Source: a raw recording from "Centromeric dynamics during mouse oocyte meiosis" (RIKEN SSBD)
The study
A collection of confocal time-lapses of mouse oocytes in meiosis, following SUMO, PIAS ligases, Sgo2 and PP2A at centromeres, and centromeric cohesion. This set compares tagged SUMO2 and SUMO3 in a conjugatable (gg) form, which can be attached to target proteins, and a non-conjugatable (ga) form, which cannot.

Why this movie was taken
It is one SUMO2gg oocyte (form taken from the folder name), and one of two recordings in its session, probably consecutive parts; which part is not stated. It was not chosen for what it shows and may be uneventful. Green is tagged SUMO2; magenta is not named for this set and is probably H2B-mCherry (chromosomes). Single view, maximum projection of 10 planes 2.7 µm apart, so depth is lost and overlap of colours may not mean contact. 0.085 µm per pixel, field 30 µm. 15 frames, about 9.41 min apart, 0 to 131.7 min; the meiotic stage at the first frame is not recorded. Whole-field jumps are probably microscope re-centring. Smoothed, gamma 0.8, one fixed contrast per channel for this movie; bleaching uncorrected, so dimming is ambiguous.

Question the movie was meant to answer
Where is conjugatable SUMO2 relative to the chromosomes, and does its distribution or level change over the recording?

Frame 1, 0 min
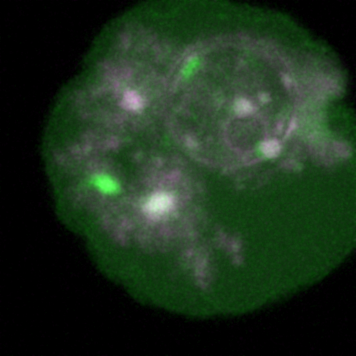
This is a mouse oocyte still in prophase I, and the large lit disc is probably its germinal vesicle (the nucleus) rather than the whole cell: about 27 µm across is right for that nucleus, whereas a full-grown oocyte measures about 75-80 µm. Tagged SUMO2 fills the nucleoplasm, while the surrounding cytoplasm is nearly dark, so the nuclear envelope still appears to be keeping the compartments apart.

In other work, UBC9, helped by ligases such as PIAS proteins, joins SUMO2 to its targets through its terminal diglycine, and SENP proteases remove it. On meiotic resumption the envelope breaks down and the chromosomes condense into bivalents, whose centromeric cohesion must survive anaphase I. The gg form can enter this cycle; the frame alone cannot separate attached from free SUMO2.

The chromatin, presumably marked by H2B, is still decondensed, forming hazy clouds and a thin rim around a roughly 11 µm sphere, probably the nucleolus, with a smaller ringed body projected over it. Bright compact knots, some at the rim, are probably chromocentres of clustered pericentromeric heterochromatin, and several coincide with SUMO2, as reported for endogenous SUMO in mouse oocytes (PMC9194678). At least two SUMO2 bodies have little chromatin signal, suggesting separate nuclear bodies. The same study found no endogenous PML bodies in mouse oocytes, so ordinary PML bodies are unlikely and their identity is open. The nucleus has an indented outline, which could precede breakdown, but one frame cannot show that.

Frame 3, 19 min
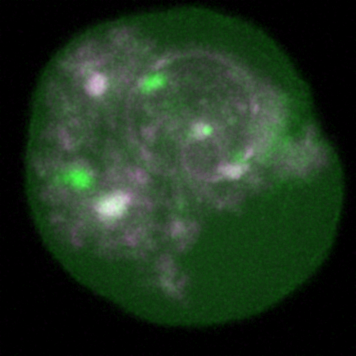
The oocyte stays in prophase arrest or just before envelope breakdown: its germinal vesicle still retains SUMO2 against a dark cytoplasm, and its chromatin has not condensed into bivalents. The nuclear outline changes shape, with the notch beside the nucleolus shallower by 19 min and the opposite flank rounder. This weakens my suggestion that indentation signalled imminent breakdown. In other mouse oocytes, cytoskeletal forces make the envelope fluctuate, a plausible cause here.

The nucleolus and its associated chromocentres shift about 3 µm relative to chromatin across the nucleus, suggesting that the nucleus partly rotates or deforms while its broad organisation persists.

SUMO2 remains in the two large chromatin-poor bodies; their dimming at 9 min and recovery by 19 min could reflect movement between widely spaced optical planes. A compact SUMO2 focus, roughly 1 µm across, appears by 9 min beside a nucleolus-associated chromocentre and persists. SUMO conjugates may be accumulating there, but a fainter body already nearby at 0 min may simply have come into focus.

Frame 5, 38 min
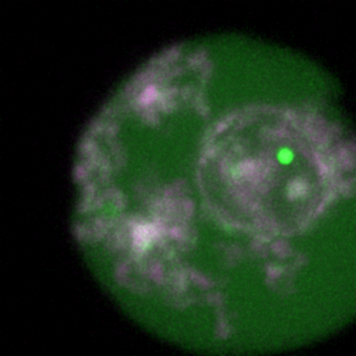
The oocyte still has an intact germinal vesicle, but SUMO2 is redistributing inside it. The two large chromatin-poor bodies give way in turn: the one beside the nucleolus thins to a crescent on its rim by 28 min and is gone by 38 min, when the other, still bright at 28 min, is only a faint patch. Meanwhile the compact focus grows from about 0.9 to 1.4 µm, stays round and brightens, and SUMO2 in the chromatin-free nucleoplasm rises modestly. SUMO2 may therefore be leaving the older bodies for the free pool and the growing focus as conjugates are made and removed, or bodies may be fusing, though no merger is visible and nuclear rotation could carry some out of the imaged planes.

The focus now lies about 3-4 µm from its former chromocentre, so my suggestion that conjugates were accumulating at that heterochromatin is weakened. SUMO2 also fades from one peripheral chromocentre.

Chromatin draws into coarser clumps along the envelope and around the nucleolus, leaving cleared nucleoplasm. This could be early condensation, but bivalents have not formed.

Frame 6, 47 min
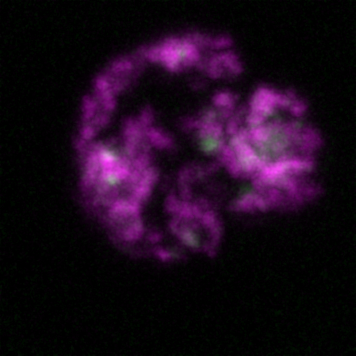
The oocyte has resumed meiosis: its germinal vesicle broke down between 38 and 47 min. The SUMO2 pool that filled the nucleus is gone while chromatin remains bright, so neither focal drift nor gradual bleaching explains the loss. With the envelope permeable, free SUMO2 would spread through a cytoplasm roughly 20 times larger in volume, which could leave it nearly invisible. SUMO2's round bright focus has also gone or faded, perhaps because SENP proteases or CDK1-driven disassembly dismantled it.

What survives is on the chromatin. A weak SUMO2 haze covers nearly all of it, strongest over the old nucleolar cluster, with brighter spots on or beside several dense knots. Because freely diffusing SUMO2 should have left, this probably includes conjugates retained on chromosomes, some at pericentromeric heterochromatin, but no centromere marker confirms this; one spot near the old nucleolar side could be a remnant body.

The chromatin has condensed into thick masses, supporting early condensation at 38 min. It still outlines a shell about 20 µm across, while the nucleolar rim has collapsed into a compact cluster, consistent with nucleolar disassembly. Individual bivalents are not yet resolved.

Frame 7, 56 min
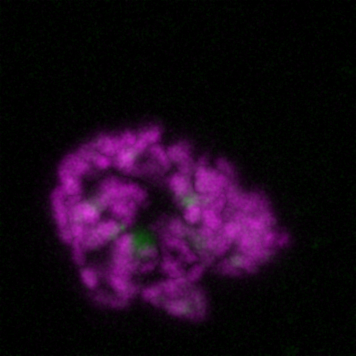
The chromosomes are gathering inward during early prometaphase I, the stage that follows envelope breakdown. The shell of chromatin contracts from about 19 to 17 µm along its shorter axis, its upper arc folds roughly 4 µm in toward the rest, and the gap beside the old nucleolar cluster closes. In other mouse oocytes, actin and newly nucleated microtubules gather chromosomes at this stage, but neither is labelled here. Chromatin now looks lumpier and more even in brightness, with less prominent chromocentres. Condensing bivalents may be pulling those clusters apart, although none can be traced individually yet.

SUMO2 does not refill the space around the chromosomes, which fits lasting dilution into the cytoplasm. Small weak spots persist on or beside several chromatin masses. A rounder, chromatin-poor SUMO2 body about 2 µm across now lies in a gap among the chromosomes that was dark at 47 min. It could be a surviving nuclear body carried into the imaged planes or a reassembled one, so my suggestion that the bright focus had been dismantled is less secure.

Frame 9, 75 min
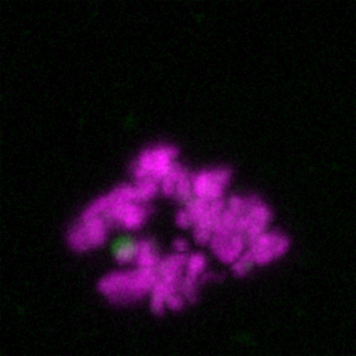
The chromosomes continue to condense and gather in prometaphase I. By 66 min the thin arc left from the nuclear periphery has collapsed into the main group, shortening its narrow axis from about 17 to 15 µm. That axis then barely changes to 75 min, while the chromatin resolves into thicker, brighter, blunt-ended blocks around a gap. This fits condensin-driven compaction of bivalents that are still touching, though none can be counted. The gap could mark early chromosome arrangement around spindle microtubules, but these are unlabelled.

Most sharp SUMO2 spots fade from the chromatin by 66 min, leaving perhaps one faint spot at an outer edge by 75 min. A weak SUMO2 haze nevertheless still covers nearly all the chromatin, well above the cytoplasm and at a similar level at both times. This weakens my idea of stable retention specifically at pericentromeric heterochromatin: SENPs may have removed conjugates there, while others probably remain along the chromosomes.

The roughly 2 µm SUMO2 body persists at about the same size, partly hidden by chromatin at 66 min, and its peak brightens by roughly 30% to 75 min. It could be gathering more SUMO2 or sitting nearer an imaged plane. Chromatin signal overlaps part of it, possibly only in projection.

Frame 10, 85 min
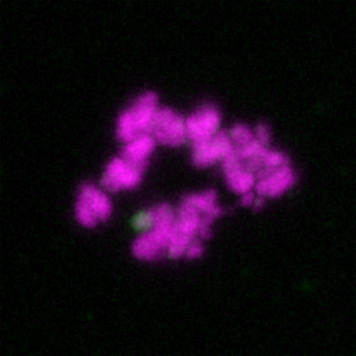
The chromosomes are separating from one another and arranging as an open ring, now well into prometaphase I. The chromatin's overall span holds near 19 by 14 µm, but its central gap widens from about 3 to 5-6 µm. Thick blocks form an arc on one side and a separate group on the other, and one block at the arc's end, roughly 3-4 µm long, stands nearly alone and is probably a single bivalent. In other mouse oocytes, chromosomes individualise on the surface of a microtubule ball and then form a belt around the early spindle. The unlabelled gap could hold such microtubules.

The SUMO2 body stays at the edge of the same chromosome group, partly overlapping it, as that group shifts away from the arc. This suggests it is tethered to chromatin, although projection could mimic contact. It narrows slightly, to about 1.6 µm, but its peak is no dimmer. The weak SUMO2 haze over all the chromosomes persists, and the faint spot at the arc's outer edge remains beside small chromatin knobs, so some SUMO2 is still retained on the chromosomes.

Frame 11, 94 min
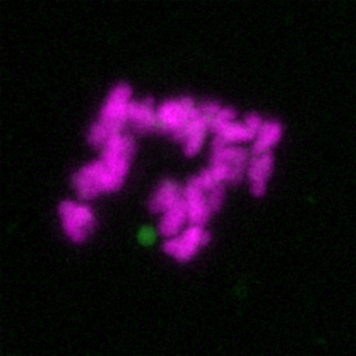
The oocyte's bivalents continue to individualise and rearrange in prometaphase I while the overall group stays about 19 by 15 µm. The formerly separate chromosome group now joins the arc on one side, turning the ring into a horseshoe. Several chromosomes appear as distinct rods, including one about 3-4 µm long at the far end, and the lone probable bivalent shifts about 2 µm outward. Microtubule pushing and early kinetochore interactions could drive this rearrangement, but it is not yet a metaphase plate.

The SUMO2 body persists at about 1.5 µm across, now round, evenly lit and visibly clear of chromatin in the horseshoe's opening. Because it moves a little over 1 µm while its neighbouring chromosomes shift the other way, my tethering idea is weakened, and the earlier overlap was probably projection. Its peak is steady although it has narrowed since 75 min, so slow shrinkage is possible without loss of its concentrated core. The faint SUMO2 spot at the chromosomes' outer edge is no longer evident, and no centromere-like SUMO2 pattern has emerged. The haze over the chromosomes is still present but about a quarter weaker than at 85 min.

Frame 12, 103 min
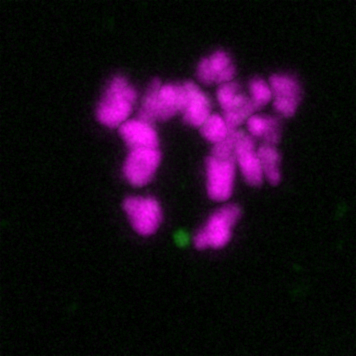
The oocyte's bivalents have become much better individualised in prometaphase I, about an hour after envelope breakdown. Continuous stretches of chromatin now resolve into roughly 15 short, blunt bodies. A mouse oocyte has 20 bivalents, so several probably still overlap in projection. Continued condensation and microtubule forces spreading chromosomes apart are likely causes.

The horseshoe also closes in: the lone bivalent ends about 6 µm from the chromosome across the opening, down from 9 µm, while the opposite flank splays into separate rods. The elongated, chromatin-free centre is compatible with a prometaphase belt around a young spindle, but spindle and kinetochores are unlabelled, and no metaphase plate has formed.

The SUMO2 body remains clear of chromatin, slightly smaller at about 1.3 µm but no dimmer at its peak. It and its neighbouring chromosome both shift about 3 µm, keeping nearly the same spacing, which makes my dismissal of tethering less secure, although re-centring or shared cytoplasmic movement could do this. SUMO2 shows no centromere-like pattern on the separated bivalents, but a weak haze still covers them, about 40% lower than at 85 min. Some conjugates may remain along the chromosomes. Its fall while the body keeps its peak suggests removal from chromatin rather than bleaching alone.

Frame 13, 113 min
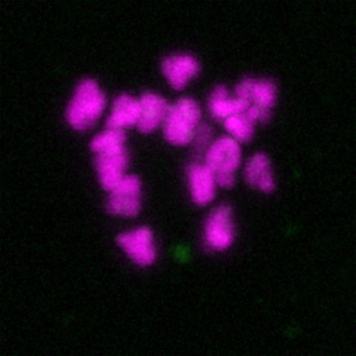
The oocyte's bivalents continue to individualise in prometaphase I, with separation now outpacing gathering. One outer bivalent has detached from the group beneath it, another stands alone on the opposite flank, and roughly 16-18 bodies can be distinguished, nearer the expected 20. The horseshoe still encloses a chromatin-free centre, which widens slightly from about 4 to 5 µm, so the closing-in at 103 min has not continued. Chromosomes shift by different amounts, roughly 1-3 µm, so re-centring alone cannot explain the rearrangement; microtubule pushing and sliding probably contribute. One oval body with a dim centre could be a ring bivalent with two chiasmata, or overlapping chromosomes. There is no metaphase plate.

The SUMO2 body is dimmer and less sharply bounded, though no smaller, perhaps from dissolution, focus or bleaching. Its formerly closest chromosome turns and moves away, opening the gap from about 0.3 to 1 µm, which again weakens tethering to that bivalent. The SUMO2 haze on the separated chromosomes has fallen to about half its 85 min level, and no discrete pattern appears on them.

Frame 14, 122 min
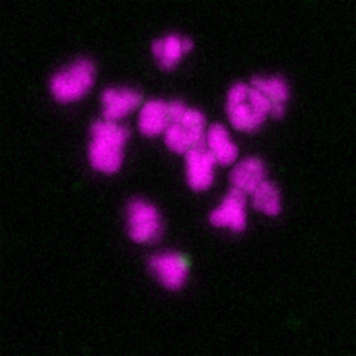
The oocyte's chromosomes are spreading outward in prometaphase I, so separation still outpaces gathering. The group grows from about 18 by 18 to 20 by 22 µm, with outer bivalents moving about 2 µm away while several inner ones barely shift; that difference argues against simple re-centring. The lower bivalent on one flank also separates, breaking the horseshoe into clusters and single chromosomes. In other mouse oocytes, a growing microtubule ball carries chromosomes outward, helped by plus-end-directed motors on their arms. That probably contributes here, although rotation or flattening could widen the projection. One isolated body now looks cross-shaped, consistent with a bivalent held by one chiasma. There is still no metaphase plate.

The SUMO2 body hardly moves, while the long-isolated bivalent from the other side of the opening appears to travel about 3 µm and now overlaps it. The body's former neighbour instead stays on its own flank. Meeting a different chromosome favours chance or overlap in depth over tethering to one bivalent. The body shrinks to about 1 µm but its peak partly recovers, so some of the dimming at 113 min was probably focus. The other chromosomes carry only a weak, still-declining SUMO2 haze without discrete spots, so this one overlap is poor evidence for centromeric recruitment.

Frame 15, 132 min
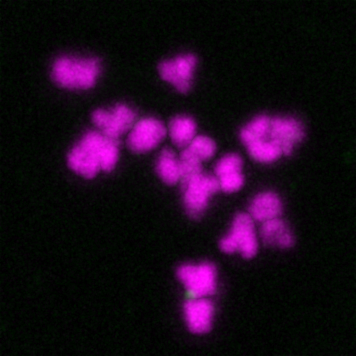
The oocyte's bivalents remain in prometaphase I, still spreading and rearranging about 85-95 min after envelope breakdown. The group reaches about 21 by 24 µm, and a compact inner cluster opens into separate bodies. Many chromosomes shift 2-3 µm in a similar direction, probably partly re-centring or whole-group movement, but those on the opposite flank diverge. The two lower bivalents appear to swing roughly 5-7 µm and line up end to end, leaving one side of the horseshoe open, though 9 min gaps make their identities uncertain. Microtubule pushing and transient kinetochore attachments could drive this. There is still no metaphase plate.

The SUMO2 body, now under 1 µm but still concentrated at its peak, lies at the junction of those two bivalents. It has stayed near chromatin but on a different side, so tethering remains unresolved. Its steady peak as it shrinks fits slow loss of material rather than simple bleaching. The SUMO2 haze on the chromosomes has dropped to about a third of its 85 min level, close to the limit of detection. SUMO2's nuclear pool disappeared at envelope breakdown, and no general centromeric pattern followed; the recording stops too early to test metaphase or anaphase.

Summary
Before envelope breakdown, the oocyte's germinal vesicle holds tagged SUMO2 in the nucleoplasm and in brighter bodies, some beside or over chromocentres (0-38 min). SUMO2 can be joined to targets by UBC9 and removed by SENPs, but fluorescence alone cannot separate conjugated from free protein. By 38 min the two large chromatin-poor bodies fade while a compact focus grows, nucleoplasmic SUMO2 rises modestly and chromatin coarsens. The envelope breaks down between 38 and 47 min: the nuclear SUMO2 pool vanishes, probably by dilution into the cytoplasm, while condensed chromatin stays bright and keeps a weak SUMO2 haze with sharper spots. Most spots fade by 66 min; the haze holds to 85 min, then declines. The chromosomes gather inward to about 75 min, open into a ring and then a horseshoe (85-94 min), and resolve into separate bivalents by 103 min. They then spread to about 21 by 24 µm by 132 min, probably driven by unlabelled microtubules. One SUMO2 body, first clear at 56 min, brightens to 75 min and then shrinks beside them. No metaphase plate forms.

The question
The movie answers it partly. SUMO2's distribution clearly changes: it fills the nucleus, with bodies and some chromocentre overlap, at 0 min; from 47 min it remains as a haze over the chromosomes, with spots, and from 56 min also as one round body. The abrupt loss at breakdown is convincing, because gradual bleaching cannot explain it. From 85 to 132 min the chromosome haze falls to about a third, while H2B does not dim and the body largely keeps its peak, so removal from chromatin is likelier than bleaching alone. No general centromeric pattern appears. A SUMO3gg oocyte from the same session goes through a similar sequence, including a persistent body. In prometaphase, another SUMO2gg oocyte shows compact SUMO2 foci on chromosomes that a SUMO2ga oocyte lacks. This suggests that conjugation matters, though stages and display contrast are not matched. Projection hides true contact, no centromere is marked, and metaphase and anaphase are not recorded here.

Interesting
1. SUMO2 bodies reorganise shortly before envelope breakdown: two fade as a compact focus grows and nucleoplasmic SUMO2 rises (19-38 min). This could be a nuclear response to rising CDK1 activity, or bodies rotating out of plane. Mouse oocytes reportedly lack endogenous PML bodies (PMC9194678), so other bodies should be considered. Confidence is low to moderate. Fast, finely spaced stacks with speckle and nucleolar markers, with and without CDK1 or SENP inhibition, would test it.

2. A SUMO2 body lies near the chromosomes from 56 to 132 min, shrinking from about 2 to under 1 µm while its peak, apart from a brief dip at 113 min, stays strong. It may be a nuclear-body remnant that survived breakdown or a new assembly. Its persistence is fairly secure, its origin is not, and it meets different chromosomes in turn, so tethering is unresolved. Photoactivating a nuclear body before breakdown, FRAP and the ga form would test origin, exchange and dependence on conjugation.

3. The bivalents gather, then spread again, with no plate about 85-95 min after breakdown. An expanding microtubule ball could carry them outward. The spreading is fairly clear, its cause uncertain, since flattening or rotation could widen the projection. Three-dimensional tracking with labelled microtubules, and kinesin-5 inhibition, would test it.

